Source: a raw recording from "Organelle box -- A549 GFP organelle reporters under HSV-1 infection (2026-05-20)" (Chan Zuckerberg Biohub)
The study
Live A549 human lung adenocarcinoma cells, each well carrying one GFP-tagged organelle marker, were left uninfected or given mCherry-tagged herpes simplex virus 1 (HSV-1) at MOI 3 and imaged on a spinning-disk confocal. The collection covers eight organelle markers.

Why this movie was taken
It is one of 16 infected fields with the COG8 marker; 9 uninfected fields (well D3) are the control. It was not chosen for what it shows. Top left: GFP-COG8, a Golgi apparatus marker, as a maximum projection that may not span the whole cell depth. Top right: label-free phase reconstructed from brightfield, one plane. Bottom left: the virus's mCherry, which fills infected cells, one plane. Bottom right: Hoechst (DNA), one plane. There are 8 frames, at 0, 3, 6, 9, 12, 15, 18 and 21 h after virus was added; 0.349 µm per pixel. Fluorescence is shown at fixed contrast with gamma 0.7, and the brightest parts can saturate. There is no correction for bleaching, drift or focus. Cells can move, divide or detach unseen between frames, and fields of one well may overlap, so they are not independent replicates.

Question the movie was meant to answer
Do the COG8 signal, the nuclei, the cell outlines and the viral mCherry signal change over 21 h after virus is added, and if so, when and in which cells?

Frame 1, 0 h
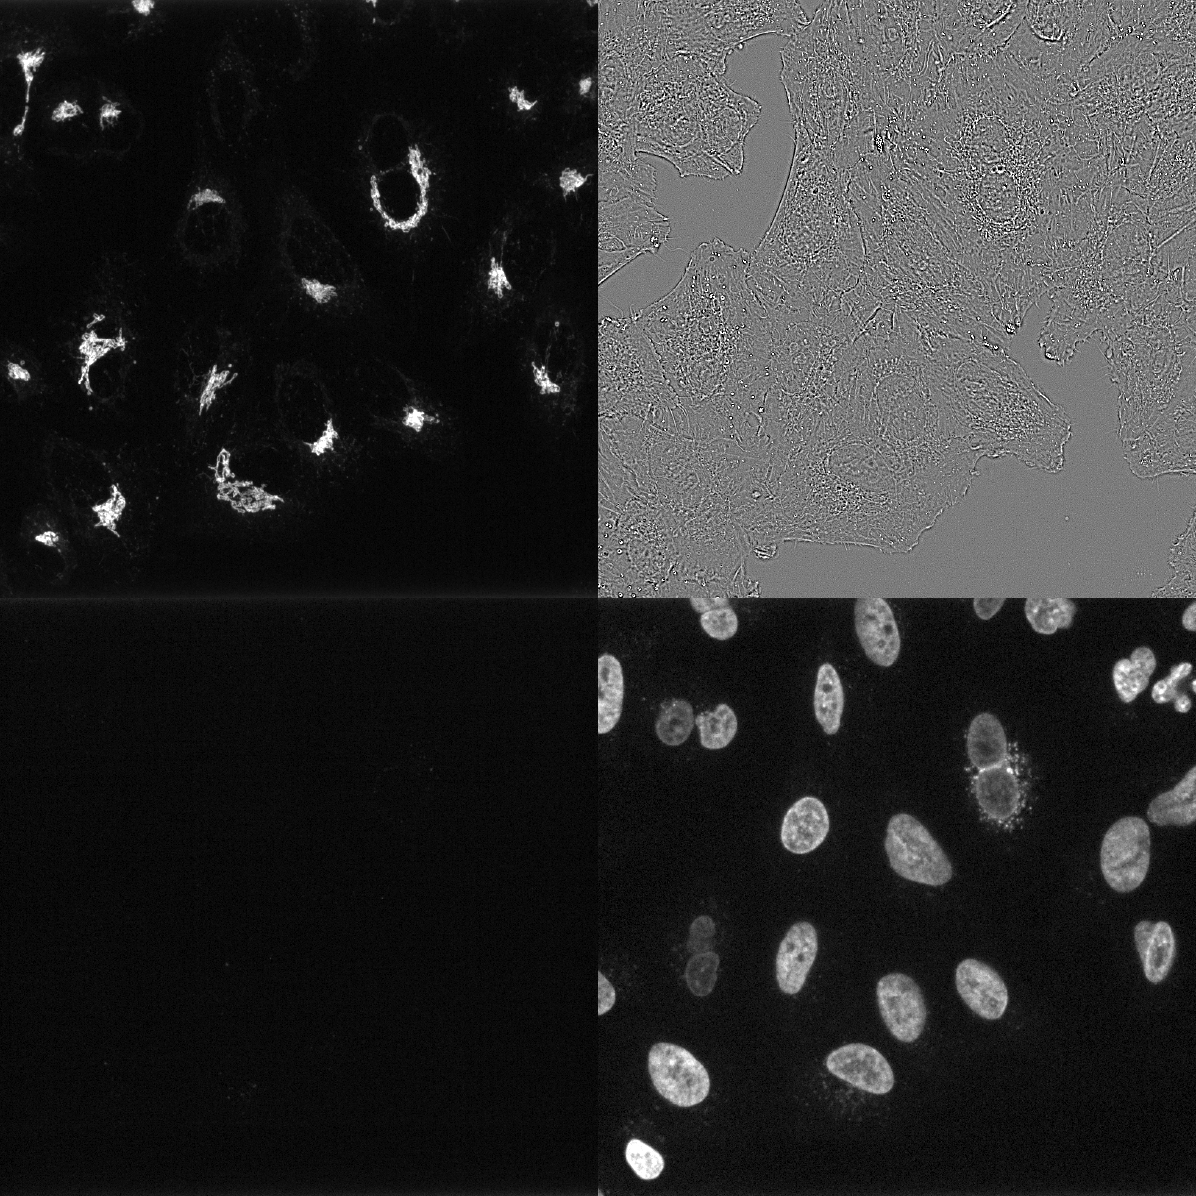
These A549 cells are in their pre-expression state, with intact secretory machinery and no detectable viral protein yet. COG8 belongs to the COG complex, which tethers vesicles recycling enzymes between Golgi cisternae, so GFP-COG8 marks where that traffic is concentrated. Here most cells gather it into one compact, ribbon-like Golgi beside the nucleus, the arrangement normally maintained by microtubules and dynein. A cell with two closely apposed nuclei wraps its Golgi around one of them. A faint haze elsewhere is probably the cytosolic COG8 pool.

The cells are flat and well spread, joined into a sheet with thin edges bordering open gaps. Most nuclei are smooth ovals with textured chromatin and dark nucleoli; a few are lobed, small and bright, or dim with Hoechst-positive cytoplasmic specks, variation that precedes any infection effect.

The mCherry channel is essentially empty, as expected: incoming HSV-1 must fuse, ride microtubules to the nucleus and express its genes before reporter accumulates. In other work, HSV-1 remodels chromatin while building nuclear replication compartments, then acquires its final envelope from trans-Golgi or endosomal membranes, often dispersing the Golgi. At MOI 3, about 95% of cells should receive infectious virus if delivery is random. The experiment asks whether Golgi, nuclear and shape changes follow reporter expression, cell by cell.

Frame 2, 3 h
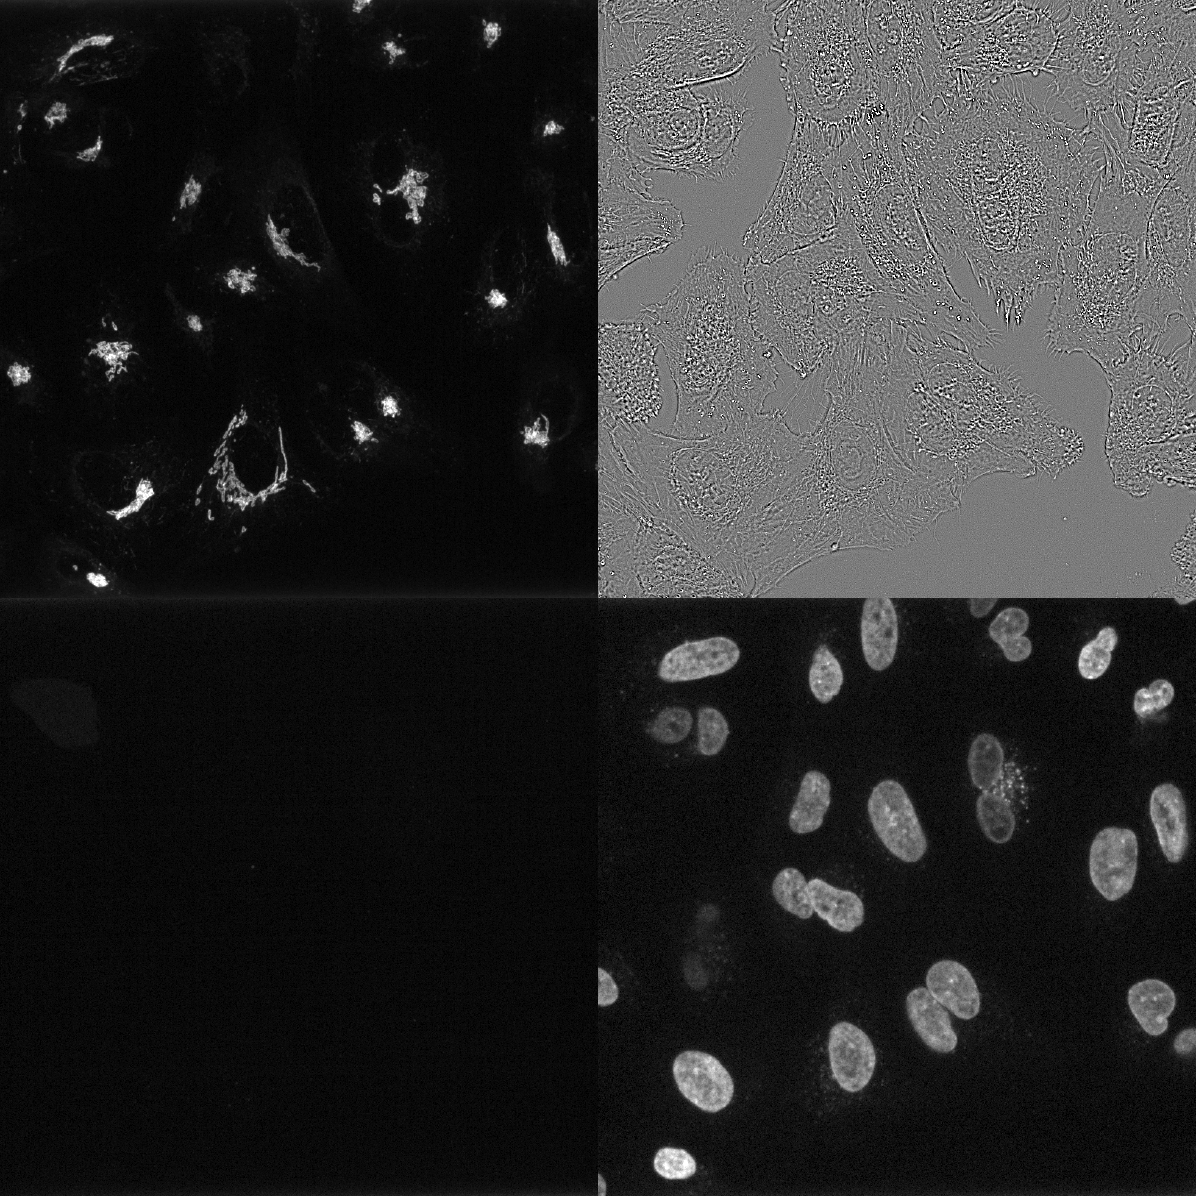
The first cell has begun to make detectable viral protein. At the left edge of the sheet, faint mCherry fills one flat cell, apparently the one with the dimmer of two neighbouring nuclei, and its Golgi is still compact. At 3 h this fits virus that has reached the nucleus and started transcription. Elsewhere the reporter is undetectable, which doesn't rule out infection still below detection.

Two reporter-negative cells have reshaped their Golgi. The binucleate cell has drawn its ring-like Golgi into a cluster beside and between its nuclei, and its Hoechst-positive specks have gathered on the same side. Those specks are probably lysosomes or endosomes, so dynein may be pulling both toward the centrosome. A cell lower in the sheet instead spreads its Golgi around the nucleus, with separate short elements. Uninfected A549 fields also contain cells with ring-like or extended Golgi, so ordinary remodelling is enough to explain this, though pre-reporter infection isn't excluded.

Cells remain spread and migrate, bringing some nuclei side by side, so not every identity is certain. Nuclei show no consistent replication-compartment pattern.

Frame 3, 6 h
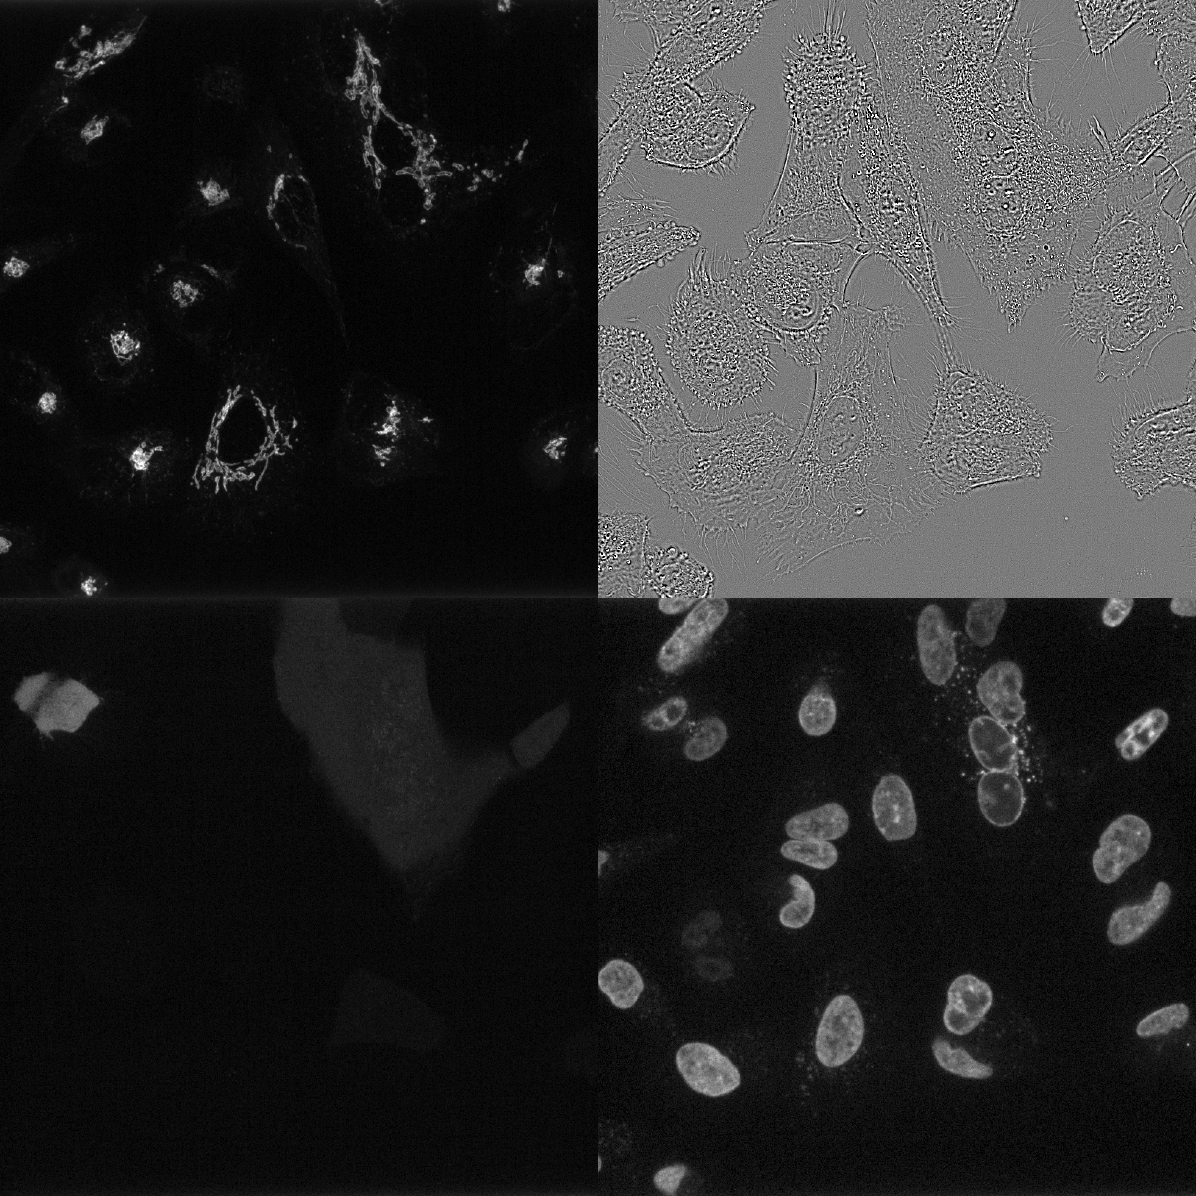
HSV-1 gene expression is spreading, and nuclear and Golgi remodelling now accompany it. The first positive cell has brightened strongly: its nucleus holds two Hoechst-poor chambers, and its Golgi, compact at 3 h, is reduced to a few faint remnants. Weaker mCherry has appeared in the large binucleate cell, a narrow neighbour and, very faintly, the upper cell of the lower pair. Each contains a nucleus with cleared chromatin: both nuclei of the binucleate cell, only mildly rimmed before, now have Hoechst mainly at the rim, while the narrow cell's is patchily hollow. This fits viral replication compartments displacing host chromatin.

The binucleate cell may have fused with two neighbours. Their nuclei have moved close to its own, near-uniform mCherry spans all four, and the Golgi has opened from a cluster into a long, branching network. HSV-1 glycoproteins can drive such fusion, though overlapping cells remain possible.

The lower pair's two compact Golgi have loosened into clumps. A reporter-negative cell keeps its extended perinuclear Golgi, so that shape alone doesn't mark infection. Gaps widen as cells retract, leaving fine fibres, including around reporter-negative cells; uninfected sheets close their gaps over the same hours.

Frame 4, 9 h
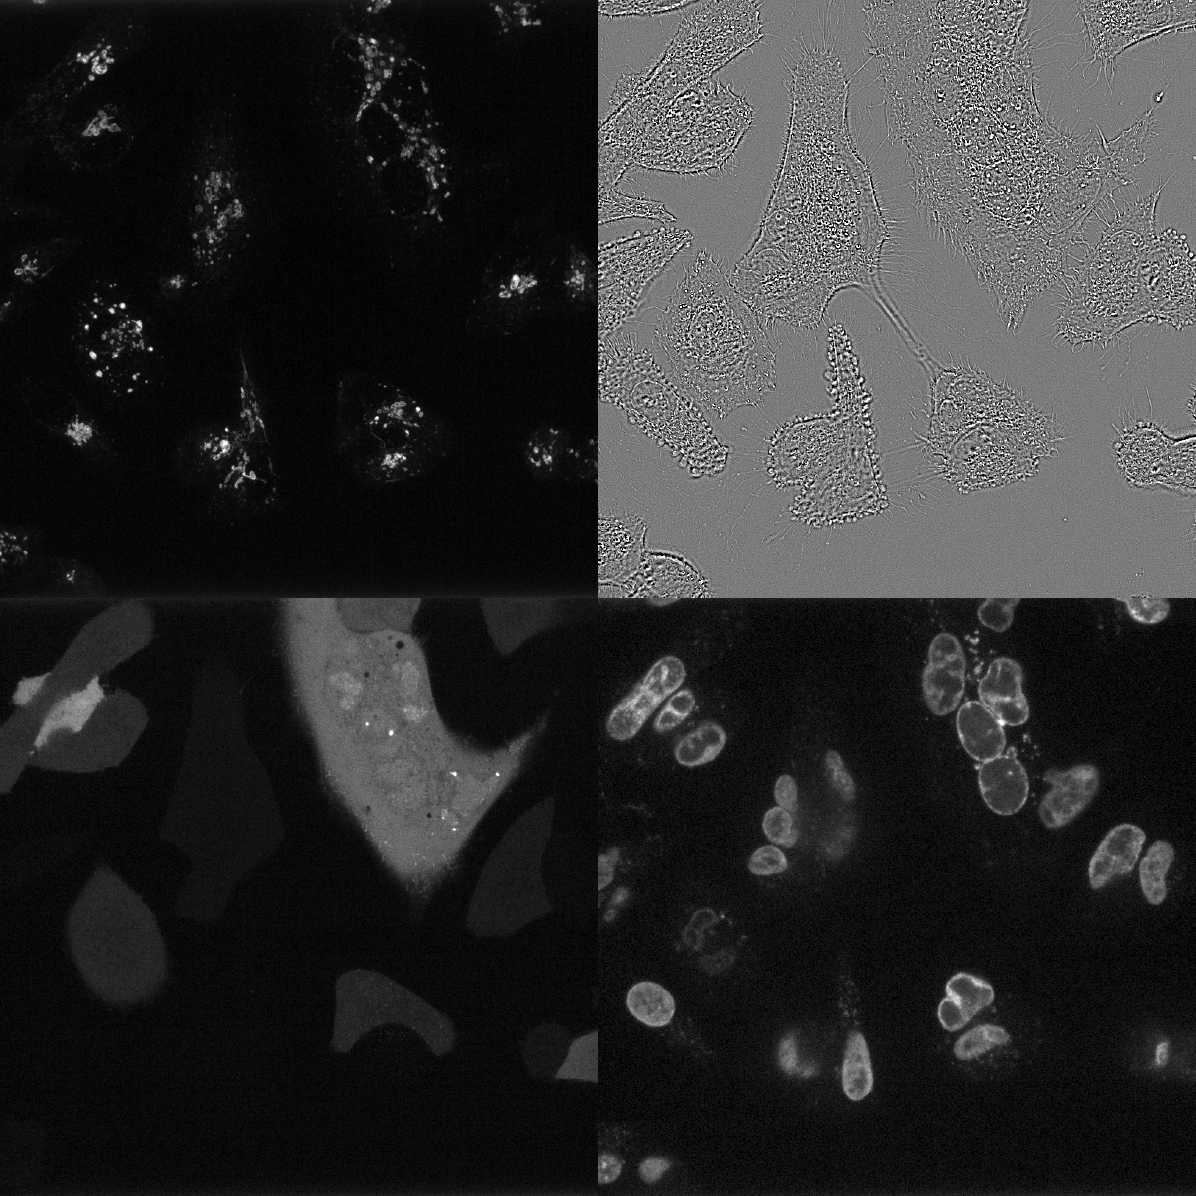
HSV-1 expression now spreads across most of the sheet, and Golgi fragmentation becomes common among expressing cells. In the large multinucleate mass, mCherry has brightened sharply and the branching COG8 network has broken into separate bodies. The narrow neighbour's boundary has disappeared and its nucleus has moved inward, strengthening the case for fusion. The two upper nuclei, textured at 6 h, now have Hoechst-poor regions that match patches of stronger mCherry, probably replication compartments.

A second fusion has probably happened in the centre. At 6 h several separately outlined cells lay there, each with its own COG8 signal; now one tall cell encloses several nuclei, fills evenly with barely detectable mCherry and holds a single loose Golgi cluster. A small reporter-negative cell at its base keeps its own Golgi.

A newly positive cell toward the left has exchanged its compact Golgi for scattered bright bodies. Yet a positive cell beside the first infected one already has a hollowed nucleus while its Golgi stays fairly compact, so the two changes aren't locked together. A reporter-negative cell at lower left keeps a smooth nucleus and compact Golgi.

Two adjoining lower cells, one with the extended Golgi, have contracted together with beaded, bleb-like margins and no detectable mCherry; early infection or mechanical retraction could explain this. Cells cover about 64% of the field, down from 83% at 3 h, while uninfected sheets have nearly closed.

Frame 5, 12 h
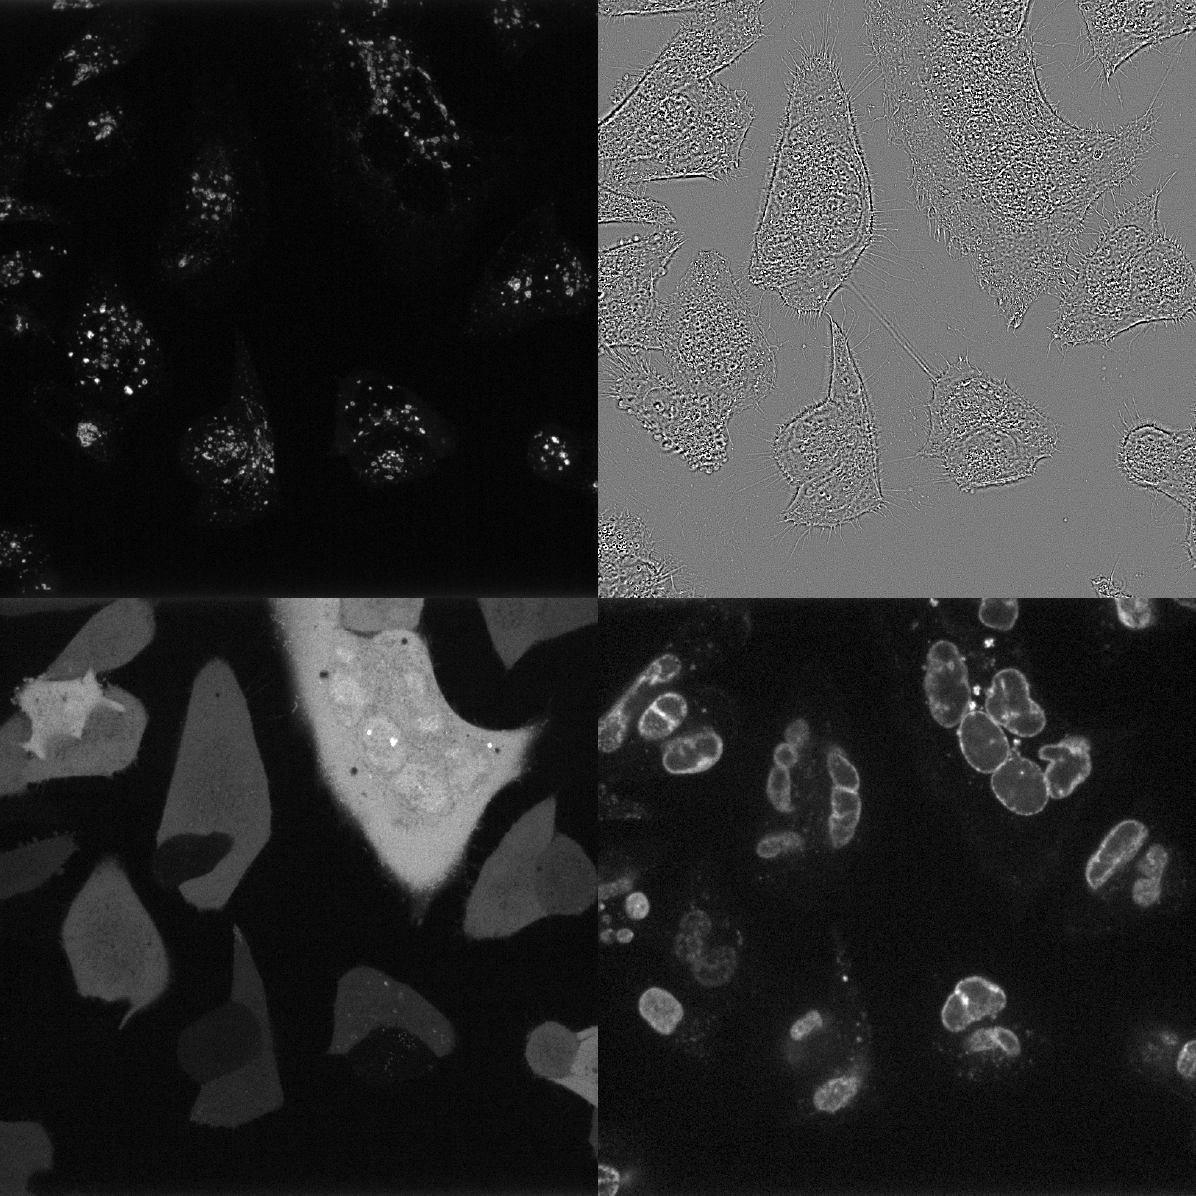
HSV-1 gene expression has now reached nearly every cell, and Golgi breakup is following it more closely. The tall central cell has gone from barely detectable to clear mCherry, while the small cell at its base stays much dimmer. Along one side of the tall cell, Hoechst-poor chambers are separated by thin chromatin bands, as expected if replication compartments enlarge and squeeze host DNA between them; because this cell holds several nuclei, some bands may be contacts between neighbouring nuclei. The right-hand pair has also brightened, and its compact Golgi has loosened into scattered bodies.

The contracted lower-left pair has re-spread without blebs, so that contraction was reversible rather than terminal. New mCherry fills its narrow cell somewhat more strongly than the rounder partner. Their long Golgi elements have become mostly puncta even though reporter is faint, so dispersal can begin at low expression.

In the multinucleate mass, reporter keeps rising and a fifth nucleus, now indented, abuts the cluster, strengthening the fusion reading. One reporter-negative cell toward the lower left still keeps a smooth nucleus and compact Golgi, although its margin is beaded; uninfected fields also keep compact Golgi, arguing against a dish-wide cause.

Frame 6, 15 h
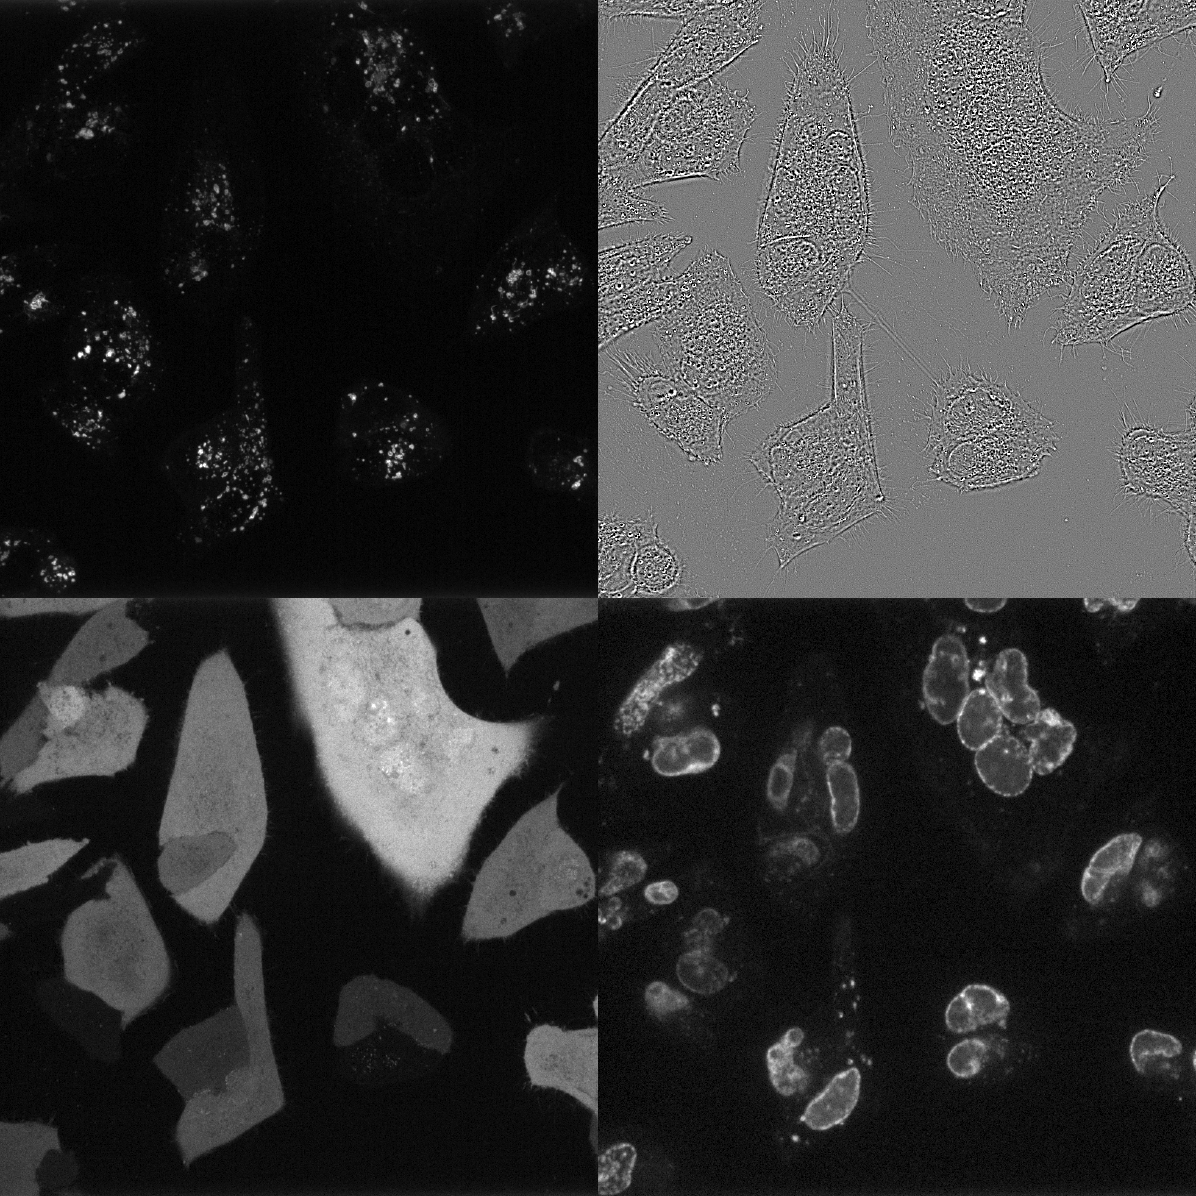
HSV-1 expression has now reached the lower-left holdout: the cell shows faint mCherry, and its compact Golgi has scattered into puncta. Its neighbours had already made this change, so the holdout was probably delayed rather than resistant. Its blurred nucleus may simply be out of focus. Near the left edge, another cell with a small bright nucleus beside micronuclei still keeps a compact Golgi and almost no mCherry. The small cell at the tall cell's base has brightened strongly but remains dimmer than its host.

Some replication compartments may be merging. On one side of the tall cell, a thin chromatin band is gone, leaving a smooth, hollow nucleus rimmed with Hoechst below a separate round one. A nucleus in the right-hand pair still shows a cross-band, so this isn't uniform. In the overlapping lower-left pair, one textured nucleus has become rimmed as mCherry rises.

The lower pair shows that reporter level is a poor clock: mCherry hasn't risen and is nearly absent from one cell, yet both nuclei are hollowed and both Golgi fragmented.

The first infected cell has contracted from a spiky patch to a small round one, and a nucleus there has blurred, suggesting rounding and lifting. Its neighbour brightened, so fusion is also possible. Elsewhere, sharp mCherry steps between touching cells indicate that fusion isn't general. In the multinucleate mass, the five nuclei pack tighter and mCherry-rich granules multiply in two.

